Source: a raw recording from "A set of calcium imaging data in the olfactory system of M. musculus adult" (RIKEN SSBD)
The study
The authors use in vivo two-photon GCaMP imaging at several stages of the adult mouse olfactory system (sensory neurons, their terminals in glomeruli, mitral/tufted cells) to compare activity during nasal airflow and during odors.

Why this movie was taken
It is one of a series of short scans of the dorsal olfactory bulb recording ongoing activity in an anesthetized mouse. The file name suggests Fig. 2D; its exact role there is unknown. GCaMP3 (brighter when calcium rises) is in mitral/tufted cell dendrites in glomeruli. No odor is listed, and sniff times and airflow condition are unknown. Both panels show the same 509 x 56 µm strip, 0.66 µm per displayed pixel. Top: fluorescence, gray, lightly smoothed. Bottom: dF/F against the whole-movie mean, blurred by 5 µm: black no change, red to yellow to white increases, blue to cyan decreases. Blue therefore means below the movie's average, not necessarily inhibition. There are 120 frames, 0.061 s apart, 0.0 to 7.3 s. No motion or bleaching correction; slow drift or tissue movement can mimic signals. Individual glomeruli are not labelled.

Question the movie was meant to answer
Without a listed odor, does dendritic calcium signal change over time, and if so where in the strip and with what timing?

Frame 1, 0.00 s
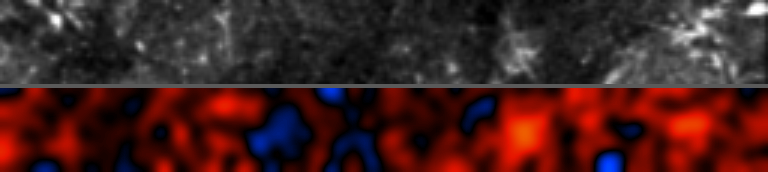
Mitral and tufted cells, the output neurons of the olfactory bulb, each send an apical dendrite into a glomerulus, where its tuft receives glutamate from sensory axons that share one odorant receptor. Periglomerular and short-axon cells shape this input. Depolarization and back-propagating spikes open calcium channels in the tuft, and GCaMP3 brightens as it binds the calcium, lagging and smoothing the spikes. From other work, many sensory neurons also respond to the pressure of nasal airflow (PMC8007577), so breathing can drive glomeruli rhythmically without odor. The scan asks whether such ongoing activity appears here, and whether glomeruli share its timing.

The labelled dendrites form textured patches and bright strands separated by dimmer neuropil, probably several glomeruli and the spaces between them, though resting brightness also depends on how much GCaMP each cell expresses. At this moment much of the strip sits modestly above its movie average. The strongest excess lies over a compact bright tuft, with another over the dense strands beside the largest textured patch, while dim neuropil mid-strip is at or below average. The tufts may be in a shared active phase, but bleaching from a brighter start or a focus shift could look the same. Bleaching only lowers the signal, so later rises, especially repeated ones, would argue against it.

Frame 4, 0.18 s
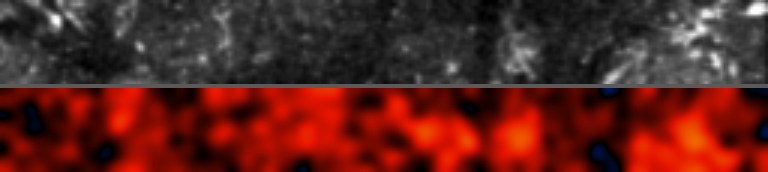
Mid-strip dendrites probably take in calcium during this interval, joining tufts that were already elevated. The dim neuropil there stays at or below its average through 0.06 s, then crosses above it by 0.12 s, first in the part farther from the compact tuft. By 0.18 s its mean is about 8% above average, and the excess extends almost to that tuft. The tuft stays high throughout, while the large textured patch strengthens toward the end, so these regions do not rise in step.

A rise over one to two frames fits GCaMP3 reporting a burst of spikes or synaptic drive, perhaps airflow-driven sensory input, though no sniff record can confirm it. Averaged over that neuropil, photon noise is only about 1%, so the rise is real, and bleaching cannot produce it. Its breadth suggests many fine dendrites or out-of-focus signal rather than one tuft. The bright strands hold their positions, which argues against a large sideways shift, but a small focus change remains possible.

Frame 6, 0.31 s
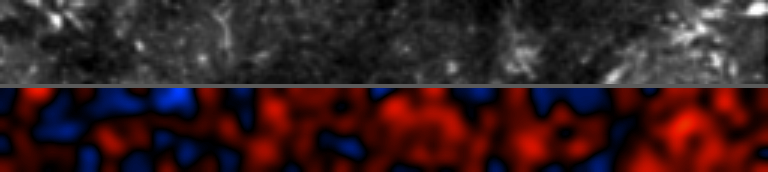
The widespread excess falls away, and part of this is probably dendritic calcium clearing after a shared burst. Dendrites at the end of the strip opposite the largest textured patch weaken first, by 0.25 s, while mid-strip neuropil, the compact tuft and the large patch remain high. By 0.31 s the fall is general: the far end is patchily below average, mid-strip is down from about 8% to 3% above it, and the tuft and large patch are reduced but still mostly above it.

The far-end-first fall mirrors the earlier far-end-first rise. Pumps and exchangers clear calcium after firing, and GCaMP3 dims over roughly 0.2 s in beating heart cells (PMC4630588), so a partial fall over two frames is quick but possible. The large patch and tuft drop most within a single frame, harder for calcium alone, so a small focus shift, perhaps from breathing, may add to it. Bleaching after scan onset could also contribute to this first broad fall.

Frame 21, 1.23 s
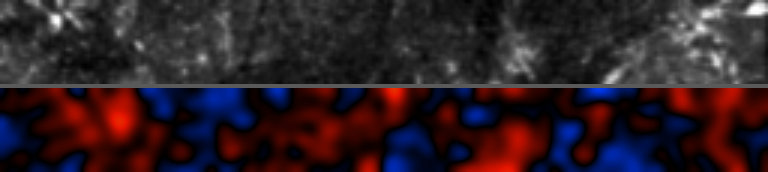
Calcium in the mid-strip dendrites probably rises and falls about every 0.36 s, a rhythm of roughly 2.8 Hz. The neuropil beside the branched strand bottoms at 0.37, 0.74 and 1.10 s, peaks at 0.55 and 0.92 s, and is climbing again by 1.23 s. The swings after 0.55 s are 7 to 10%, against photon noise near 1%, so they are not flicker. In other work, anesthetized rodents breathe at 2–4 Hz and most tufted cells show calcium locked to the sniff without odor (PMC7378796). Breath-driven sensory input would therefore fit, and GCaMP3 would blur such a rhythm without erasing it. Breathing also moves tissue in depth, which could add to the swings, and no sniff record separates them.

The far-end textured neuropil swings at nearly the same times. The large patch keeps its own course, below average from 0.43 to 0.86 s and peaking near 0.98 s, slightly after mid-strip.

The compact tuft stays near or above average throughout. Its mitral and tufted dendrites may hold calcium raised by sustained glomerular input, though slow bleaching or drift could also leave it brighter early in the movie.

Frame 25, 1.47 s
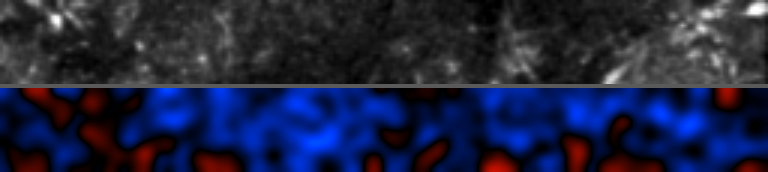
Most of the labelled dendrites descend into another low, probably the falling phase of the mid-strip rhythm joined by a slower dip elsewhere. At 1.29 s mid-strip dendrites peak as a block about 80 µm wide, close to the median mouse glomerulus (78 µm; PMC12686850), then fall to about 5% below average by 1.47 s. That trough comes 0.37 s after the last one, so it keeps the beat. A far-end cluster stays partly elevated.

The large patch is out of step: it is already low at 1.29 s, while mid-strip is at its peak, and is lowest near 1.41 s, although its upper strands hold out until about 1.35 s. Glomeruli losing excitatory drive at different times as pumps clear calcium would fit this. The bright strands hold their positions, which argues against a large sideways shift, but uneven movement in depth may contribute, and reduced drive cannot be distinguished from inhibition.

The compact tuft also falls mostly below average, keeping only a lower-edge excess, which weakens my suggestion of sustained input there.

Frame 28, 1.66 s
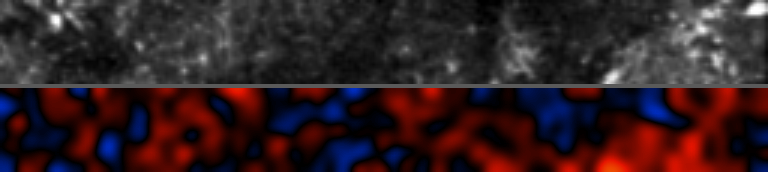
Calcium probably rises again in the labelled dendrites, with different regions recovering in turn. Far-end dendrites, including the textured neuropil there, move broadly above average by 1.53 s and are strongest in that neuropil at 1.59 s. The compact tuft and nearby neuropil turn mostly positive over the same frames. The process at the large patch's lower edge brightens at 1.59 s, and the patch's lower part rises clearly only at 1.66 s, as the far end weakens. Mid-strip neuropil climbs about 5% out of its trough but only reaches its average, so this is a weak cycle there.

This staggered recovery would fit glomeruli receiving excitatory drive at different phases of one breath, far end first and large patch last. Mid-strip lows at 0.37, 0.74, 1.10 and 1.47 s now give four evenly spaced troughs, a rhythm of about 2.8 Hz within the breathing range of anesthetized rodents (2–4 Hz; PMC7378796). Breathing also moves tissue in depth, so these small swings cannot yet separate sensory drive from motion.

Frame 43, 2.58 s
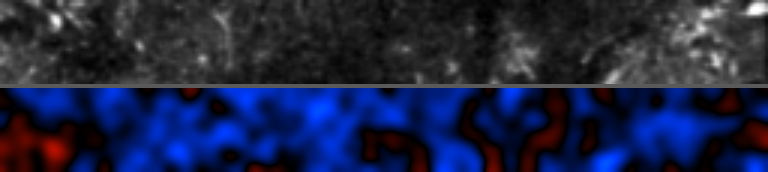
Dendrites in the large patch stay raised for about 0.5 s with pulses riding on top, while mid-strip keeps its own beat. The patch core peaks at 1.72, 2.02 and 2.33 s, dips only partly at 1.90 s and briefly to just below average at 2.21 s, then is largely low by 2.58 s. A bright process at its lower edge stays high from 1.59 to 2.02 s and then dims. Repeated glomerular drive arriving before calcium has cleared would produce pulses on a raised level. A focus change may contribute: at 2.58 s a thin oblique strand beside the patch, toward the compact tuft, is crisp in that frame alone.

Mid-strip neuropil falls to its low at 1.78 s, peaks at 1.96 s, falls again near 2.2 s, peaks at 2.33 s and bottoms at 2.52 s. The 2.8 Hz rhythm therefore continues even when other regions do not dip with it, which fits differently driven glomeruli better than uniform movement. By 2.45–2.58 s most regions are low together, apart from a far-end corner and scattered fringes near the compact tuft.

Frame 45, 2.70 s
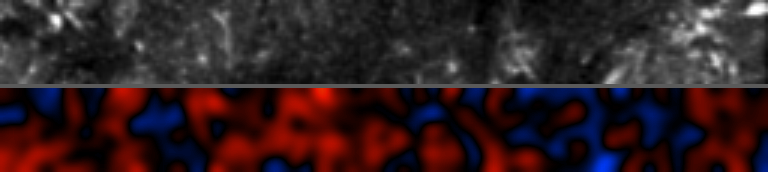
Fine dendrites in the mid-strip neuropil probably take up calcium again, as the rhythm returns on time and ends the strip-wide low. Their mean climbs from about 5% below average at 2.58 s to 4% above at 2.70 s, 0.37 s after the previous peak. Part of the far end and the outer side of the large patch are already positive at 2.64 s. The compact tuft stays mixed. The rest of the large patch lags, still strongly low at 2.64 s and only mixed at 2.70 s, with its lower-edge process below average throughout.

A rise this quick is possible for GCaMP3 after a burst of shared sensory drive, and the lag could mean that glomeruli receive it at different phases. The thin oblique strand beside the patch, crisp at 2.58 s, fades as the neuropil brightens, so a brief local depth shift may contribute there. It does not recur with the mid-strip peaks and troughs seen so far, so it is a poor explanation for the rhythm itself.

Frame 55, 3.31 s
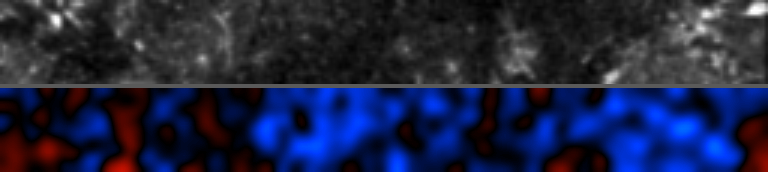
One glomerulus-like territory of mitral/tufted dendrites probably takes up calcium while its neighbors barely respond. The textured neuropil beside the branched far-end strand is mostly below average at 2.88 s and patchy at 3.01 s. It peaks at 3.07 s, when the excess spreads past the branched strand, and by 3.13 s it stands as a coherent block about 60–75 µm wide with low tissue on both sides, fading by 3.31 s. That size fits a mouse glomerulus, and its borders fit a tuft cluster excited by its own receptor-specific axons. A strip-wide focus shift would not readily select this patch, although local movement remains possible.

Mid-strip neuropil keeps its beat at a lower level: it leaves its 2.70 s peak, bottoms at 2.94 s, only returns to its average near 3.01–3.07 s, and is about 6% below by 3.25–3.31 s. Each region's share of a cycle thus varies from one cycle to the next. The large patch stays mixed to low, then falls strongly by 3.31 s.

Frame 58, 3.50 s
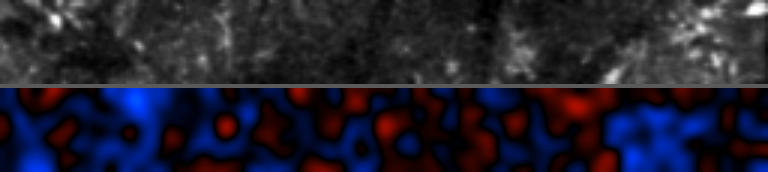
The mitral/tufted dendrites in the large patch probably remain in a low-calcium state while much of the tissue outside it brightens and partly dims again. The patch's core stays below average in every frame from 3.31 to 3.50 s, and only its outer and upper margins become mixed. Reduced glomerular drive could produce such a low, although inhibition or a lasting local depth change could too.

Mid-strip neuropil climbs from about 6% below average at 3.31 s to a weak peak at 3.44 s, then returns to average by 3.50 s, another cycle of its 2.8 Hz rhythm. The excess shifts along the strip: far-end side first, then spots nearer the compact tuft, and at 3.50 s the tissue between tuft and large patch, as the far end falls. A similar far-end-first order appeared near 1.6 s. It could reflect glomeruli driven at different breathing phases, but a tilting movement of the bulb could produce the same sequence. The textured far-end neuropil rises only slightly here, so its stronger block at 3.13 s is not repeated.

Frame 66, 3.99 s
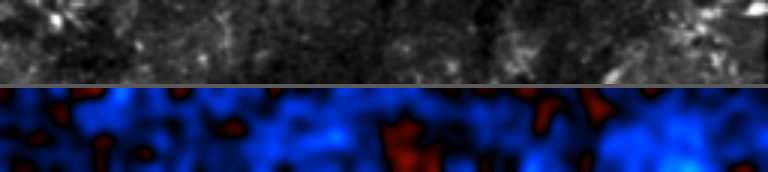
The mitral/tufted dendrites in the large patch recover gently and then dim abruptly. Their core reaches its average by 3.56 s and sits just above it to 3.80 s, with stronger excess in the lower and outer parts, then falls to about 10% below by 3.99 s. Building glomerular drive could explain the climb. The fall, about 11% in 0.2 s, is steep for calcium clearance, so a depth shift may contribute, though the bright strands hold their positions.

Mid-strip neuropil completes another cycle: a trough near 3.62 s, a peak at 3.74–3.80 s and a trough at 3.99 s that coincides with the patch's fall, while tissue around the compact tuft stays mixed. A small cluster between mid-strip and tuft is above average at 3.99 s, too briefly to call activation.

Mid-strip lows at 2.94, 3.25, 3.62 and 3.99 s remain about 0.36 s apart. Widespread lows occur when the patch's slower swings happen to coincide with one of these troughs, so they need no separate slow breathing rhythm.

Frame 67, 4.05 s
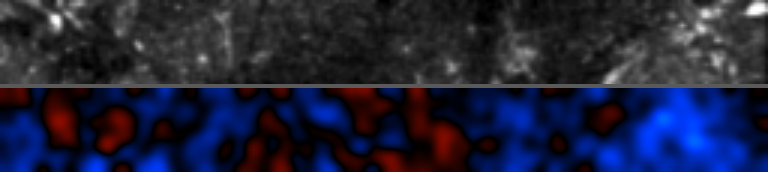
Mid-strip dendrites begin another rise over this single frame while the large patch stays low. Their mean climbs from about 6% below average to 1% below, leaving a patchwork; a rise is due now if the 0.36 s rhythm continues, so this is probably the start of a shared calcium uptake rather than noise.

The mitral/tufted dendrites in the large patch stay almost wholly below average, now for a third frame. Calcium lowered by weaker glomerular drive could persist this way, though the abrupt onset still leaves room for a depth change. The thin strand beside the patch that was crisp at 2.58 s is not clearly sharper now, so there is no sign that the same focal position has returned.

The positive cluster between mid-strip and the compact tuft persists, but its excess spreads and shifts toward the tuft. A fixed dendritic tuft would be expected to brighten in place, so this is weak evidence for local activation. The tuft itself is mostly low, so the regions again recover unevenly.

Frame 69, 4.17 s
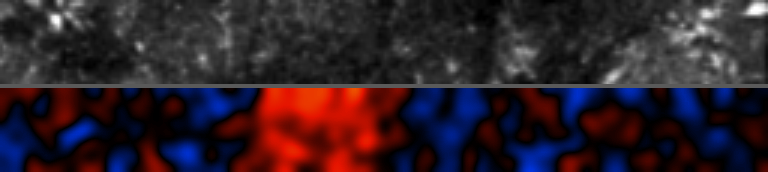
Mitral/tufted dendrites in the mid-strip territory beside the branched strand probably fire together and take up calcium, in the strongest cycle yet of their rhythm. This tissue is patchy to low at 4.05 s, rises to about 6% above average at 4.11 s and about 9% at 4.17 s, filling a block about 80 µm wide across the strip. The peak comes 0.37 s after the last one, so the block is an unusually large beat rather than a new kind of event.

The width fits one glomerulus, whose dendrites share receptor-specific input, and a rise within one to two frames is possible for GCaMP3 after a synchronous burst. Neighboring tissue stays near average and the branched strand and bright spots hold position, so strip-wide motion is unlikely, though local movement remains possible. Breath-timed airflow is a plausible trigger, but the sniff record is missing, and why this cycle is larger than the others is unknown.

The large patch lifts from low to mixed separately.

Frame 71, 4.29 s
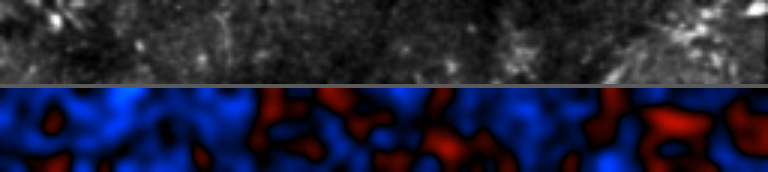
The mid-strip dendrites lose their shared excess within about 0.12 s, completing the large beat. The block keeps most of its excess at 4.23 s, weakening first on the side toward the compact tuft, then breaks into a patchwork around average by 4.29 s. GCaMP3 dims over roughly 0.2 s in beating heart cells (PMC4630588), so this fall is fast for clearance alone. Pumps could achieve much of it if the dendrites' resting level lies well below the movie average, with a breath-timed depth shift perhaps steepening it. The block still behaves like earlier beats, rising and falling in the same place within one cycle, so its brevity does not by itself argue against a glomerular burst.

Far-end dendrites fall from mixed to broadly low over the same frames. The block's far-end border stays in place, with somewhat higher signal on the block's side.

Dendrites in the upper part of the large patch gain a modest excess at 4.23 s that strengthens by 4.29 s, against the far-end fall. Local drive is possible, though two frames are too few to tell.

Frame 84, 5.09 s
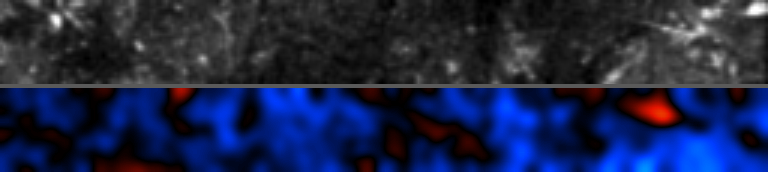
A single mitral/tufted process at the large patch's upper edge probably accounts for the clearest lasting signal, and either calcium or focus could hold it. Its excess persists from 4.29 to 5.09 s, strongest near 4.7–4.85 s, narrowing onto a thin oblique strand that lengthens and sharpens by 4.54 s. Meanwhile the rest of the patch becomes broadly low and its lower-edge process dims. Sustained firing could keep one dendrite's calcium high, but the lengthening and the opposite change in the other process suggest a small depth shift. The rest of the strip keeps its texture, so such a shift would have to be local. This is not the strand that was briefly crisp beside the patch at 2.58 s. The upper-patch gain I attributed to possible local drive is probably mostly this strand.

Mid-strip dendrites keep their rhythm, with a patchy peak at 4.42–4.54 s, a trough at 4.66 s, a strong peak with far-end neuropil at 4.85 s and a trough by 5.09 s. The large patch does not join them, which suits glomerulus-specific drive better than one movement of the whole field.

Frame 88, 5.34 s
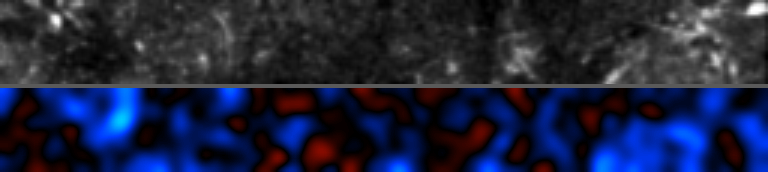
Dendrites in the mid-strip territory beside the branched strand probably share another beat of calcium, on schedule and in the same place as the large block at 4.17 s. They are about 5% below average at 5.09 s, begin rising nearest that strand at 5.15 s, and peak at 5.21 s, 0.36 s after the last peak, over about 75 µm. Weaker excess spreads toward the compact tuft at 5.28 s before the territory breaks into a patchwork by 5.34 s. The repeated return to one territory, with its border again near the branched strand, strengthens the idea of a glomerulus receiving rhythmic input, perhaps with breathing. Repeated local movement in time with breathing could recur there too.

The large patch stays low throughout, while the oblique strand's excess shrinks to a remnant. If a single depth shift caused both, the patch should have begun recovering, so my focus explanation is incomplete; reduced glomerular drive may contribute to this low.

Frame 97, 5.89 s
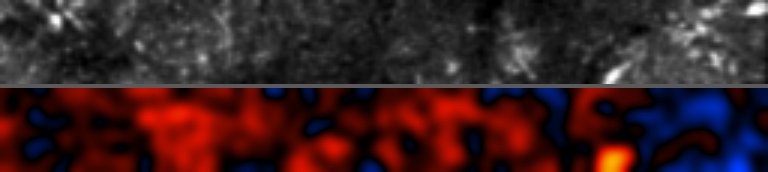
Calcium probably rises and stays high in one mitral/tufted process at the large patch's lower edge. The process is below average at 5.34 s, slightly positive by 5.52 s, strongly raised by 5.64 s, and still strong at 5.89 s. A rise held this long suits GCaMP3 reporting continued firing in a single dendrite. Much of the patch brightens with it near 5.6 s, then falls low by 5.77 s, so process and patch no longer dim together as in earlier lows. The process could instead have moved into focus, since it also looks sharper and longer.

Elsewhere, one weak cycle travels along the strip: a small excess passes from far-end and mid-strip dendrites at 5.52 s toward the compact tuft by 5.64–5.71 s, then mainly the tissue beside the patch by 5.77 s, when mid-strip is at its trough. Far-end dendrites lead again at 5.83 s, and by 5.89 s most dendrites outside the patch have risen, strongest in the far-end textured neuropil beside the branched strand. Glomeruli driven at different breathing phases could produce this order, but so could tilting tissue. Because the rise is so widespread, it adds little support for isolated activation there.

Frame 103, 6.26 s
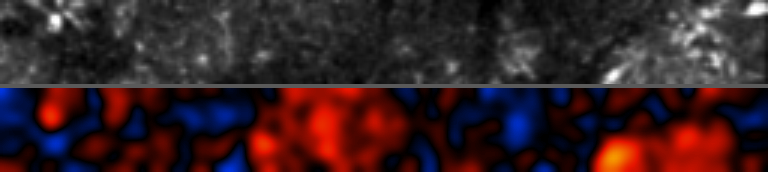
Mitral/tufted dendrites in the mid-strip territory beside the branched strand brighten together again, continuing a beat that has not stopped since the scan began. Their wide shared rise peaks at 5.95 s and falls back only to average by 6.07 s, leaving a smaller excess nearer the compact tuft. By 6.26 s they form a block about 80 µm wide, while the far-end textured neuropil and the tuft are mixed to low. This is about the eighteenth peak, on average 0.36 s apart, although their size varies and the larger blocks stand out. So regular a rhythm fits breath-timed input, but breath-timed movement would be equally regular.

The far-end textured neuropil loses its excess between 5.89 and 6.07 s, close to the pace expected of GCaMP3.

The lower-edge process stays raised for over 0.6 s, supporting sustained calcium in one dendrite. The large patch stays mostly low until 6.07 s, then its lower part rises from 6.20 s as the process weakens slightly. Drive may be spreading among its dendrites, though a focus change could also shift brightness between them.

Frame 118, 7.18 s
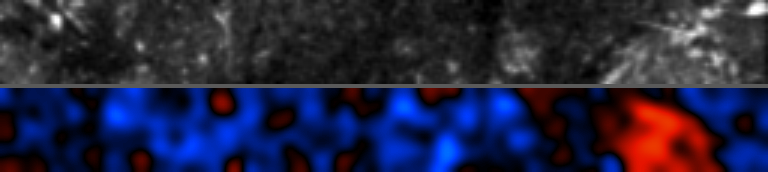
Mitral/tufted dendrites in the core of the large patch probably take up calcium while most other tissue falls below average. Their lower part turns positive by 6.75 s, the excess is weak and mixed at 6.87 s, spreads through the core at 6.99 s, and by 7.05–7.18 s holds near 10–12% in an oblique territory about 90 µm wide. Glomerular drive building over a few hundred milliseconds would suit GCaMP3. The oblique strand at the patch's upper edge is sharp again and the lower-edge process dim, as near 4.7 s, yet the core is now high. Focus alone therefore explains it less well, though the patch's changed texture still suggests some depth shift.

The mid-strip territory keeps its beat: its block is mostly gone by 6.38 s, it peaks modestly at 6.63 s, falls to its deepest low at 6.87 s together with its neighbor toward the tuft, and recovers to a weak peak at 7.05 s. Slow changes in drive or movement may set how high each beat reaches.

The lower-edge process loses its long excess by 6.56 s, consistent with firing ending or focus moving away.

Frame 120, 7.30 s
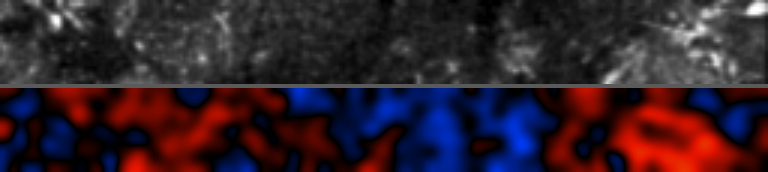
The mitral/tufted dendrites in the core of the large patch probably keep their raised calcium. Their excess, strong since 7.05 s, lasts through 7.30 s and spreads slightly toward the outer side, while its interior weakens a little. Holding for about 0.25 s while other regions change fits GCaMP3 reporting continued glomerular drive better than flicker does. The oblique strand is still visible and the lower-edge process stays mostly near or below average, so a lasting depth shift may contribute. The scan ends before any decay can test this.

Far-end dendrites recover separately: the textured neuropil is low at 7.18 s, rises first on its outer side at 7.24 s, and is mostly positive out to the branched strand and slightly beyond by 7.30 s. Mid-strip is just leaving its last trough, and tissue around the compact tuft stays low. This order has held on average through the scan: at the 2.8 Hz rhythm, far-end dendrites lead mid-strip by about 40 ms and the large patch follows it by about 45 ms. Breath-phased input or tilting tissue could each explain it.

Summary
Mitral and tufted cells extend dendritic tufts into glomeruli, where sensory axons excite them and local interneurons adjust that drive. GCaMP3 reports the resulting dendritic calcium, with a lag. Without a listed odor, the dendrites' signal kept fluctuating on two time scales. A glomerulus-sized mid-strip territory beside the branched strand, about 80 µm wide, rose and fell about every 0.36 s (2.8 Hz), with 20 peaks in 7.3 s. The rhythm was weaker in far-end textured neuropil and the large patch, and slight around the compact tuft. Slower changes ran on top: a bright start, a raised period in the large patch from 1.66 to about 2.15 s and again from 7.05 s to the end, and one lower-edge process held high from about 5.58 to 6.26 s. Repeated rises rule out bleaching as the main cause, and the swings are too large for photon noise. Depth movement remains a possible contributor.

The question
Yes for signal, partly for calcium. Dendritic signal changes over time and differs between regions. The mid-strip rhythm is stable in rate but varies in size, with the largest peaks near 0.18, 4.17 and 4.85 s. On average far-end dendrites lead mid-strip by about 40 ms and the large patch follows by about 45 ms. Its rate lies within anesthetized rodents' breathing range (2–4 Hz), and other work finds tufted-cell calcium locked to sniffs without odor (PMC7378796), so airflow-driven input is the likeliest source. Tissue also sways sideways at this rate, by only about 0.05 µm, far too little to produce the mid-strip swings, but depth movement was not measured. Without a sniff record, breathing itself remains an inference.

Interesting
1. The 2.8 Hz beat is concentrated in one territory, while neighboring tissue toward the tuft beats several times less, and three other scans in the series show a similar 2.9 Hz beat, also strong in some places and weak in others. Glomeruli may differ in sensitivity to airflow. Confidence is moderate that the beat is breath-timed and lower that it is all calcium. Record respiration and a calcium-insensitive red marker together, then block nasal airflow.

2. The lower-edge process stayed raised for over 0.6 s while most of the patch was low until 6.07 s. One dendrite may fire independently of its neighbors. Confidence is low to moderate, because it also looked sharper. Fast volumetric imaging of sparsely labelled cells would separate firing from focus.

3. The far-end-first order recurs across the scan. Glomeruli may be driven at different breathing phases, or the bulb may tilt. Confidence is moderate for the order and low for its cause. Average many breaths with motion correction, map glomeruli by odor, and check whether the order survives glutamate-receptor block.

